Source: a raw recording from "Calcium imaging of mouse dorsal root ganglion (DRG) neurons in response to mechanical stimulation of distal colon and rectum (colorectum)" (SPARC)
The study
The authors record DRG neurons while applying mechanical and chemical stimuli to the attached colorectum, to characterize colorectal afferents and locate them in thoracolumbar and lumbosacral ganglia.

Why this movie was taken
It is one of many recordings in the collection. It shows the L6 DRG of mouse 20200907 (saline group), ex vivo and still connected to the colorectum, during graded distension (steps from 15 to 60 mmHg, read from the file name). VGLUT2 sensory neurons express GCaMP6f, brighter when calcium rises; widefield. "Lyr2" probably means a second focal layer, but this is not stated. Left: fluorescence as deposited, reduced in size. Right: same field, aligned, each spot's rise over its baseline relative to its surroundings (black none, white 12%), lightly smoothed in space and time. This panel hides field-wide changes; focus shifts, movement, debris or dust can also light it up. 175 frames, one in 7 of 1225, so brief events may be missed. No time stamps, stimulus onset times or scale; complete recordings of this series last about 30 to 35 s. Only a small share of a ganglion's neurons serve the colon.

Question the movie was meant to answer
Does calcium change in any neurons of this ganglion during colorectal distension, and if so, where and when?

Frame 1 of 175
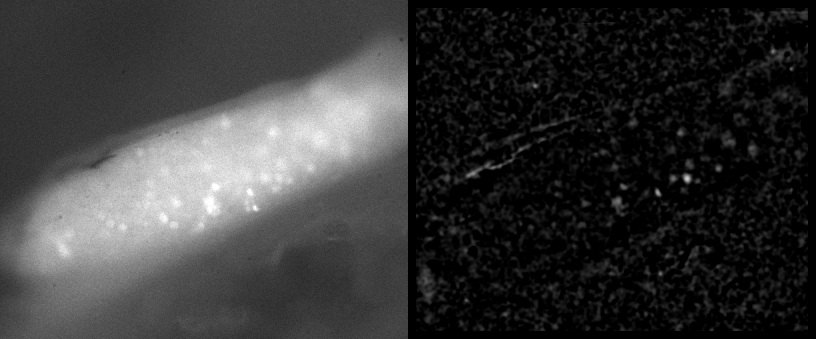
The L6 ganglion holds the cell bodies of sensory neurons, each sending one axon branch to the periphery and one to the spinal cord. At this level, colorectal afferents generally travel in the pelvic nerve. When distension stretches the gut wall, mechanically gated channels in their endings depolarize them. Spikes pass the axon's branch point near the soma, and those that invade it open voltage-gated calcium channels, so GCaMP6f brightens there. The pressure steps test which somata receive such input; low-threshold afferents should join early, high-threshold ones only at noxious pressures. Most neurons here serve other targets and should stay quiet.

Dozens of somata already stand out, many clustered along one flank of the ganglion, over a haze from VGLUT2 neurons and fibres out of focus. Their brightness reflects reporter level, depth and resting calcium together, so it does not mark them as active. A small group of somata in the middle of that flank sits slightly above baseline. They may be firing spontaneously or already driven, but early bleaching or a slight focus difference could give the same excess, and stimulus onset is unknown. The thin streak follows a dark mark at the ganglion's edge, so it probably reports tissue movement rather than an active axon.

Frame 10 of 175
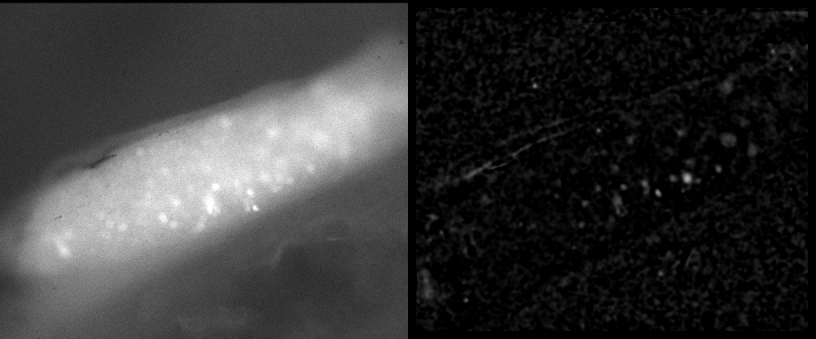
The first neurons begin to respond just as the ganglion is first pulled. It moves between frames 7 and 9 by about a quarter of a large soma's width, the kind of tug a stretched, attached gut would transmit. By frame 10 calcium has started to rise most clearly in a small soma in the middle of the main flank, and more faintly in a soma toward the opposite flank and one beside the dark mark. All were dark at frame 7 and none stands out at rest, so they are probably afferents whose first spikes are reaching the soma. The signals are new and smoothed in time, so their order is not resolved and they still need to persist.

The somata that began above baseline do not join. Several dip together at the tug, which fits a small change of focus better than a change in firing, and the strongest barely changes. The edge streak weakens along its whole length, with no signal travelling along it, which supports movement.

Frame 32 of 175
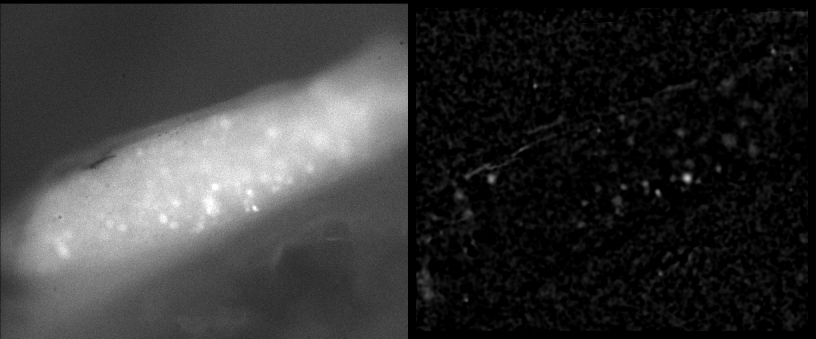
A group of neurons now fires together while the ganglion is held in its pulled position, giving the first clear volley. A main-flank soma, two neighbouring somata toward the opposite flank, and one beside the dark mark, near the end of the mark closest to the ganglion's tip, all rise between frames 9 and 14. The ganglion stays displaced until about frame 31, roughly 4 s if the recording lasts its usual length, so the shared drive is probably the first pressure step. Cells responding to the lowest step would be low-threshold afferents, which in this preparation answer 15 mmHg (PMC6513768).

The flank soma reaches a plateau almost at once and sags after frame 21. The opposite-flank pair is strongest around frames 16 to 23 and has faded by more than half by frame 30, with the tissue still displaced, as adaptation would produce. The dark-mark neuron climbs until frame 25, so its spiking probably lasted longer. Two dimmer somata at the ganglion's end join late, from about frames 23 to 28.

Round, soma-sized signals with separate time courses on a ganglion that is holding still argue against movement. The resting-bright flank somata show no comparable peak.

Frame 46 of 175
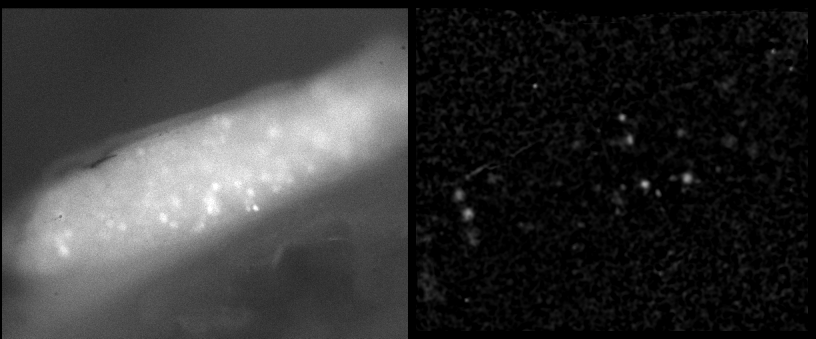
The first volley switches off and a second switches on, both in step with the pull on the ganglion. The tissue springs part of the way back at frames 31 to 33, and the neurons that were firing return to baseline by about frame 40. At frames 40 to 41 it is pulled again, farther than before, and by frames 42 to 44 at least six somata have brightened as spikes invade them: the main-flank soma and the opposite-flank pair from the first volley, two somata at the ganglion's end that are already stronger than in the first volley, and more weakly the dark-mark neuron. A dim third soma may join beside the end pair.

The return to baseline in the gap shows that the drive stopped, rather than the cells merely adapting to it, and the same scattered cells come back when the pull returns. That makes a second, larger pressure step the likeliest drive. The ganglion shifts at the same frames in two other recordings of it under the same protocol, as an externally timed stimulus would produce.

The resting-bright flank somata do not brighten, and the strongest stays elevated without a new peak, so movement alone fits poorly.

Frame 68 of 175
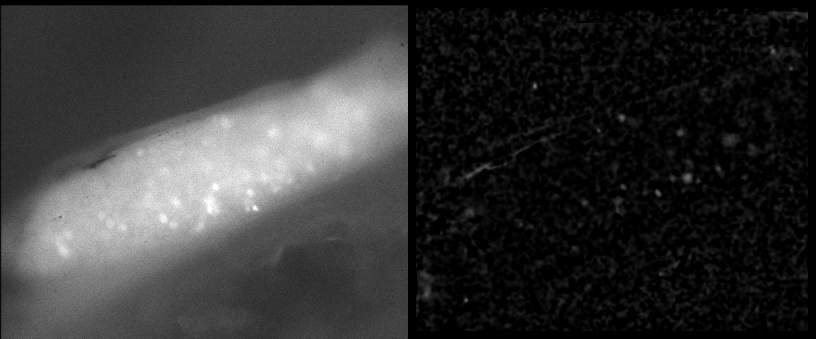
The second volley splits into brief, bursting and sustained responders while the pull is held. One end soma keeps its calcium high, strongest around frames 57 to 61. The main-flank soma and one of the opposite-flank pair also stay up until about frame 65. If the recording lasts its usual 30 to 35 s, that is roughly 4 s, far longer than a single-spike GCaMP6f transient, so these cells are probably spiking repeatedly, like slowly adapting afferents under maintained stretch. The other end soma and the other member of the pair lose most of their signal by frame 50 although the ganglion is still displaced, so they adapt or stop sooner. The dark-mark neuron fires separate short bursts near frames 48, 53 and 63.

The ganglion springs back at frames 64 to 65, and the sustained cells fall over the next few frames: by frame 68 the flank soma is almost at baseline and the end soma has lost more than half its signal. The tissue moves first and calcium follows, as expected if release of the gut ends the drive. The edge streaks strengthen because the ganglion is nearer its resting position. One resting-bright flank soma instead dims slowly from well before the release, so it is not following the stretch.

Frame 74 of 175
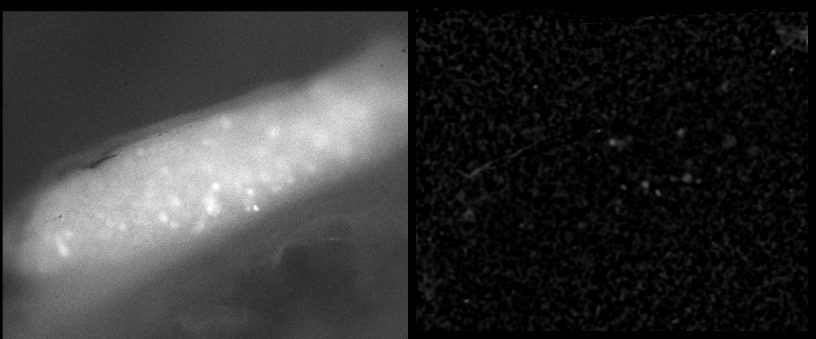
A third round of firing begins as the ganglion is pulled again. It moves between frames 72 and 74, past its earlier positions, and at frame 74 the main-flank soma that took part in both earlier volleys is up once more. The end somata and one of the opposite-flank pair are only just starting to rise, so most of the recruitment is still to come.

A small soma beside the opposite-flank pair behaves differently. It climbs between frames 70 and 74, mostly before this pull, while the pair is silent or fading. It sits slightly apart from both of those cells, so it is probably a separate neuron; spontaneous firing or input from a relaxing gut could explain activity between pulls.

Meanwhile the member of the pair that had stayed up fades to near baseline by frame 73, consistent with calcium clearance after the drive ended. The strongest resting-bright flank soma continues its slow decline without following the pulls.

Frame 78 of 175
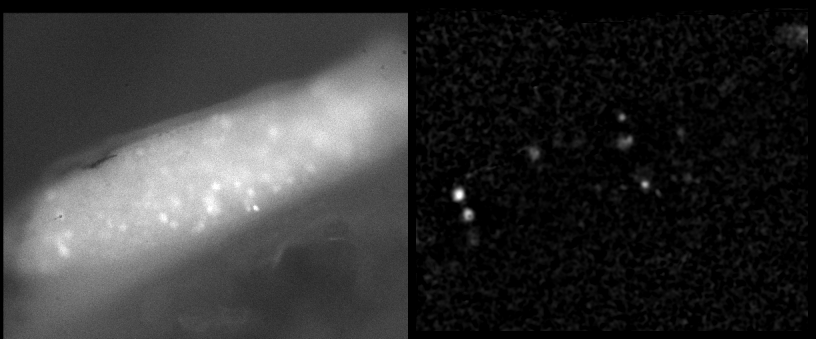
The third volley is now clear. It is the strongest so far and brings in a new neuron. As the ganglion reaches a displacement of about one large soma's width, both end somata climb steeply. The one nearer the dark mark passes twice its earlier peak by frame 78 and also stands out in the raw fluorescence. The main-flank soma peaks by frame 77, and both members of the opposite-flank pair rejoin.

A neuron near the other end of the dark mark, silent in both earlier volleys, starts at frames 75 to 76 and is still climbing. It is not the earlier dark-mark responder, which lies at the end of the mark closer to the ganglion's tip and now gives only a weak, brief signal. Joining only at a larger pull is how a high-threshold afferent would behave; in this preparation such afferents respond only to noxious steps (PMC6513768).

If the recording lasts its usual length, the onsets span under 1 s; threshold, conduction delay or receptive field could stagger them. One end soma looks ring-like because an opaque speck lies across it, so its dim centre says nothing about reporter exclusion from the nucleus. Sustained climbs after the main shift favour spiking over movement.

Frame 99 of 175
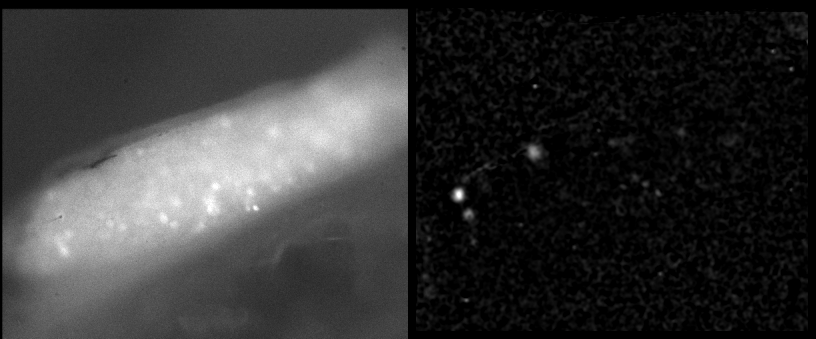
Firing narrows to a few sustained responders while the pull is held: the two end somata and the newly recruited neuron beside the dark mark. The end soma nearer the mark holds a high plateau to frame 97, at least 20% above its baseline in the raw fluorescence, and its neighbour stays bright almost as long. The new dark-mark neuron climbs more slowly, is strongest around frames 85 to 92, then eases. If the recording lasts its usual length, this is about 4 s, so these cells are probably spiking repeatedly under maintained stretch, although slow calcium clearance could prolong the signal. The dark-mark neuron of the first volley stays almost silent, so the responding set has changed as the pull has grown.

The main-flank soma sags steadily to less than half its peak by frame 95, and one of the opposite-flank pair fades too, as adaptation would produce. The other member of the pair recovers briefly near frames 88 to 92, and a dim third end soma is clearest around frames 82 to 92.

The ganglion springs back at frames 97 to 98, and all three leading cells turn downward by frame 99, so the drop most likely marks release of the stretch.

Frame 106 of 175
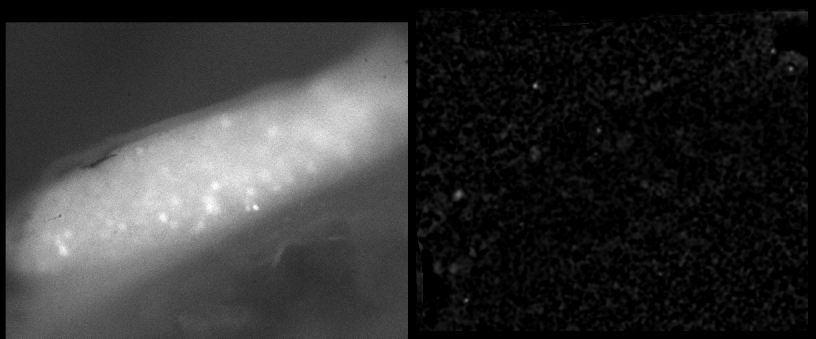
The third volley is ending: the sustained neurons stop firing, or slow sharply, and clear their calcium. The lead end soma falls to about a third of its plateau by frame 105, its neighbour is near baseline, the later-recruited neuron beside the dark mark is down to a faint trace by frame 106, and the main-flank soma reaches baseline by frame 103. If the recording lasts its usual length, this takes a little over 1 s, a plausible time for pumps and buffers to lower somatic calcium once spike-driven entry drops.

The ganglion had already sprung back before this fall and stays almost still until frame 105, so focus change explains it poorly. Cells that had sagged and cells that had held their plateau all fall together, which fits release of the stretch better than separate adaptation.

At frame 106 the ganglion jumps much farther than before. Faint patches appear over the resting-bright end somata, and the resting-bright flank somata begin to lose their remaining excess together. A shared step in both directions points to a change of position or focus, not to firing. The main-flank soma's first flicker at frame 106 may be a new response, but it coincides with the jump.

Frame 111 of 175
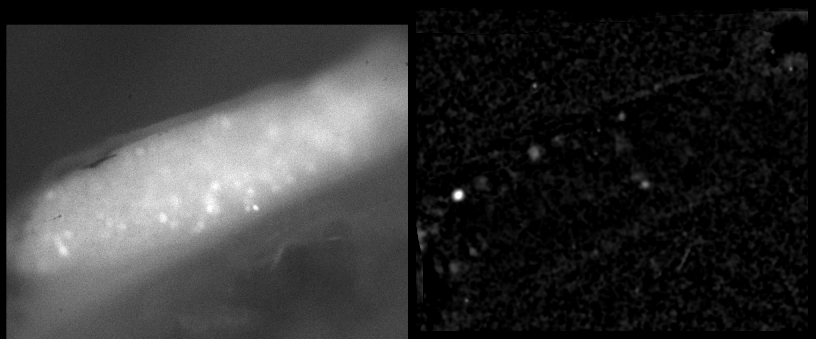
A fourth volley begins with the largest pull so far, before the third has fully cleared. The main-flank soma rises first, from frames 106 to 108. The lead end soma turns upward at frame 107, climbs steeply through frame 109 and is still high at frame 111, when it also stands out in the raw fluorescence. If the recording lasts its usual length, this takes under 1 s, so a burst of spikes probably outpaces calcium clearance. The later-recruited neuron beside the dark mark rises more slowly, and one of the opposite-flank pair joins weakly.

Not every cell follows the stronger pull. The lead soma's neighbour, sustained in the two previous volleys, gives only a flicker at frame 107 and is at baseline by frame 110. The speck lying across it stays as sharp as before, so loss of focus is an unlikely explanation; adaptation or failure of spikes to invade the soma are guesses. The first volley's dark-mark neuron also stays silent.

The resting-bright flank somata lose the last of their excess in step with the jump, while patches over the resting-bright end somata appear, so both probably report the new tissue position. The lead soma keeps rising after the shift slows, so movement does not explain it.

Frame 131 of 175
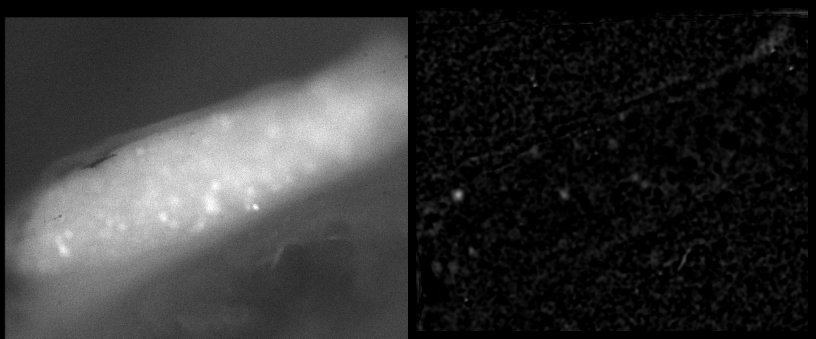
The fourth volley narrows to one sustained responder and then ends as the pull is released. The lead end soma holds its calcium high to about frame 121, dips at frame 124, recovers partly by frame 128, and drops sharply by frame 131. If the recording lasts its usual length, its high phase lasts 3 to 4 s, which fits repeated spiking by a slowly adapting afferent; the display limit hides its true peak. The later-recruited neuron beside the dark mark is strongest around frames 114 to 118 and low by frame 128, so it adapts or stops sooner. The main-flank soma weakens to a flicker while a dimmer soma beside it stays slightly raised. The lead soma's neighbour stays silent throughout, even though the ganglion is pulled about two soma widths from its starting place.

One soma runs against this decline: inside the ganglion, between the dark mark and the main flank, it builds up gradually from about frame 112 and is clearest around frames 124 to 131. It may be a high-threshold or slowly recruited responder, or independently active.

The lead soma's sharp drop coincides with the ganglion springing back at frames 129 to 131. Earlier volleys ended the same way, so loss of drive is the likeliest cause.

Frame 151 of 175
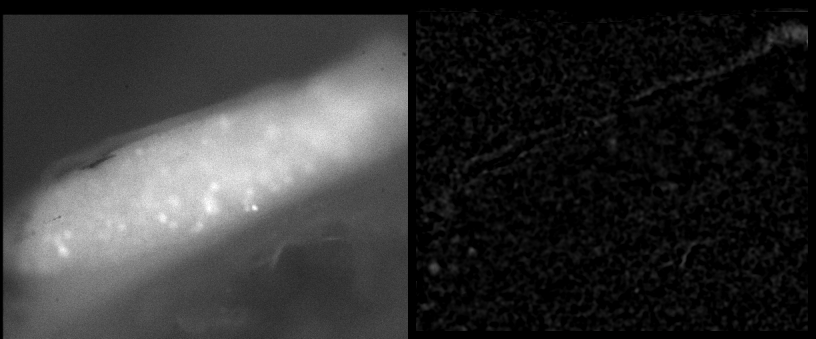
The fourth volley clears after the release, and two neurons fire while the ganglion is no longer pulled. The lead end soma is down to a trace by frame 138 and gone by about frame 147, as expected when calcium is cleared after spiking stops. The late soma between the dark mark and the main flank fades by frame 138.

The lead soma's neighbour, silent during the fourth pull, rises at frames 133 to 134, stays up through frame 138 and fades by about frame 147. A rise beside a falling cell argues against focus as the cause. In another recording of this ganglion at a different focal layer, what is probably the same soma also stays low during the fourth pull and fires after it. An off-response to release is possible, or recovery from a block caused by strong drive; both are guesses.

A small soma beside the opposite-flank pair fires from about frame 140, is strongest around frames 144 to 147 and still holds more than half its signal at frame 151. It is probably the cell that climbed before the third pull, so it does not follow the stretch as the others do and may be spontaneously active. One of the pair flickers near frame 141.

The patches at the ganglion's end persist because the tissue has not returned to its starting position.

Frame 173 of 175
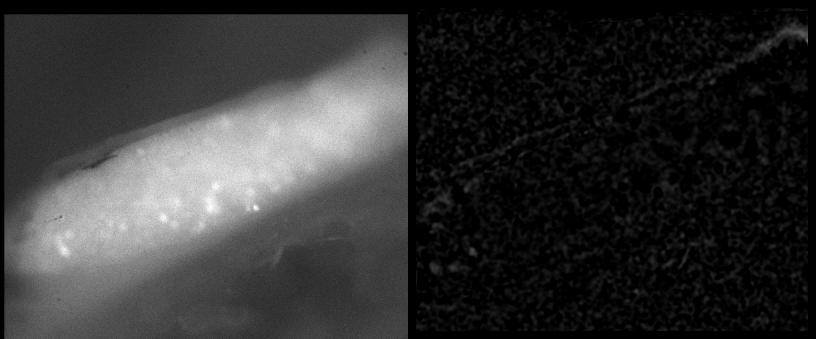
The ganglion is now quiet and still: no neuron shows a new calcium transient, and those that led earlier volleys stay at baseline. The lone soma beside the opposite-flank pair keeps some signal to about frame 155 and is lost in the background by frame 158, so its activity lasted about 3 s if the recording has its usual length, and it recruited no others. The silence that follows is about 3 s, nearly twice the gaps between earlier pulls.

No further pull moves the tissue, so the last pressure step has probably ended and the afferents simply lack a drive. Adaptation to a held pressure fits less well, because earlier volleys ended each time the ganglion sprang back.

The patches over the resting-bright end somata persist without peaks, as do the edge lines; the ganglion has settled about one soma width from where it began, which explains both. The main-flank somata remain bright in raw fluorescence without rising, a reminder that resting brightness does not mean activity. Overall, repeated firing was confined to a small, scattered set of neurons, plausibly colorectal afferents, though their target is unproven here.

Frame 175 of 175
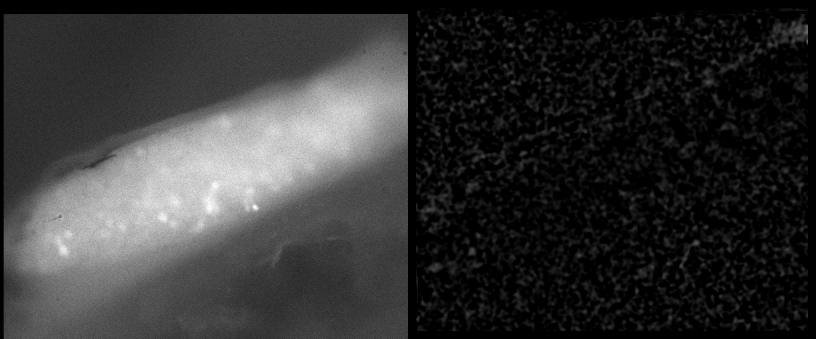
The ganglion stays quiet to the end of the recording: no neuron starts a new calcium transient, and those that led the four volleys remain at baseline. The grainier activity at frame 175 spreads evenly over tissue and empty background alike, so it is probably noise from having fewer frames to smooth at the end of the recording, not weak firing in many cells.

The patches over the resting-bright end somata hold through frame 174, then become harder to pick out, as do the edge lines. That fits drift as their shared source, but the added noise makes this weak evidence.

The silence is too short to show whether these neurons could be driven again. The recording therefore ends with a small, scattered group having fired in repeated volleys, some neurons briefly and others for seconds, while most stayed silent. Linking those volleys to particular pressures would need the stimulus record.

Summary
Spikes from sensory endings pass each DRG neuron's axonal branch point. Those that invade the soma open calcium channels, so GCaMP6f brightens. A small, scattered group fired in four volleys, each while the ganglion was pulled and held (about 24 frames), and each ending as it sprang back. The pulls grew, to about 0.4, 0.8, 1.2 and 2.2 soma widths from the start.
- Pull at frames 8-31: a main-flank soma, two toward the opposite flank and a dark-mark neuron rose by frames 10-14; two end somata joined from about frame 23.
- Pull at 41-64: the same cells returned, with the end somata stronger; some held calcium throughout.
- Pull at 73-96: the strongest volley. The end somata led in size, and a second dark-mark neuron, silent before, was recruited.
- Pull at 106-129: one end soma and the second dark-mark neuron responded strongly; the other end soma stayed silent and fired only after release.

Some cells adapted during a pull and others held calcium for seconds. The resting-bright main-flank somata mostly lost their early excess in step with tissue shifts, so focus or position explains much of it; the strongest dimmed slowly, unrelated to the pulls. The ganglion was quiet after frame 158.

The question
Yes, calcium changes in a few neurons, at the ganglion's end, beside the dark mark, toward the opposite flank and in one main-flank soma. Frames 10-33, 42-68, 74-103 and 106-135 show it; frames 46, 85 and 111 are clear examples, and 158-175 a quiet comparison. The volleys follow the pulls, and the pulls fall on the same frames in two other recordings of this ganglion, so an external timer, very probably the distension steps, set them. Published work with this preparation used 15, 30, 45 and 60 mmHg steps of 5 s (PMC6513768); four equal, growing pulls match that and give a recording of about 36 s. Movement does not explain the signals: after the last release the tissue rests as far displaced as during the third pull, yet these cells are dark. Assigning a pressure to each volley remains an inference, the cells' target is unproven, and sampling and the local-contrast display could hide brief, weak or widespread responses.

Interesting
1. The responding set changes with pull size. One dark-mark neuron is strongest in the first pull and nearly silent by the third, while its counterpart at the other end of the mark joins only at the third, and one end soma grows from weak to dominant. Low- and high-threshold afferents, with adaptation of some, could produce this. The pattern is fairly certain, the classes a guess, because pressure and order rise together. Test with randomized, repeated pressures.

2. One end soma is sustained in pulls two and three, silent in four, and fires after release (frames 133-147). Probably the same soma does this in a recording at another focal layer, and local sharpness does not change, so focus is unlikely. An off-response or a block by strong drive is possible. Moderately sure of the pattern, unsure of the cause. Test with repeated 60 mmHg steps and somatic voltage recording.

3. A soma beside the opposite-flank pair climbs between pulls (frames 70-75) and again after the last (140-156). It may be spontaneously active or sense relaxation. Low confidence, as the signal is weak. Test with unstimulated recordings and retrograde colon labelling.

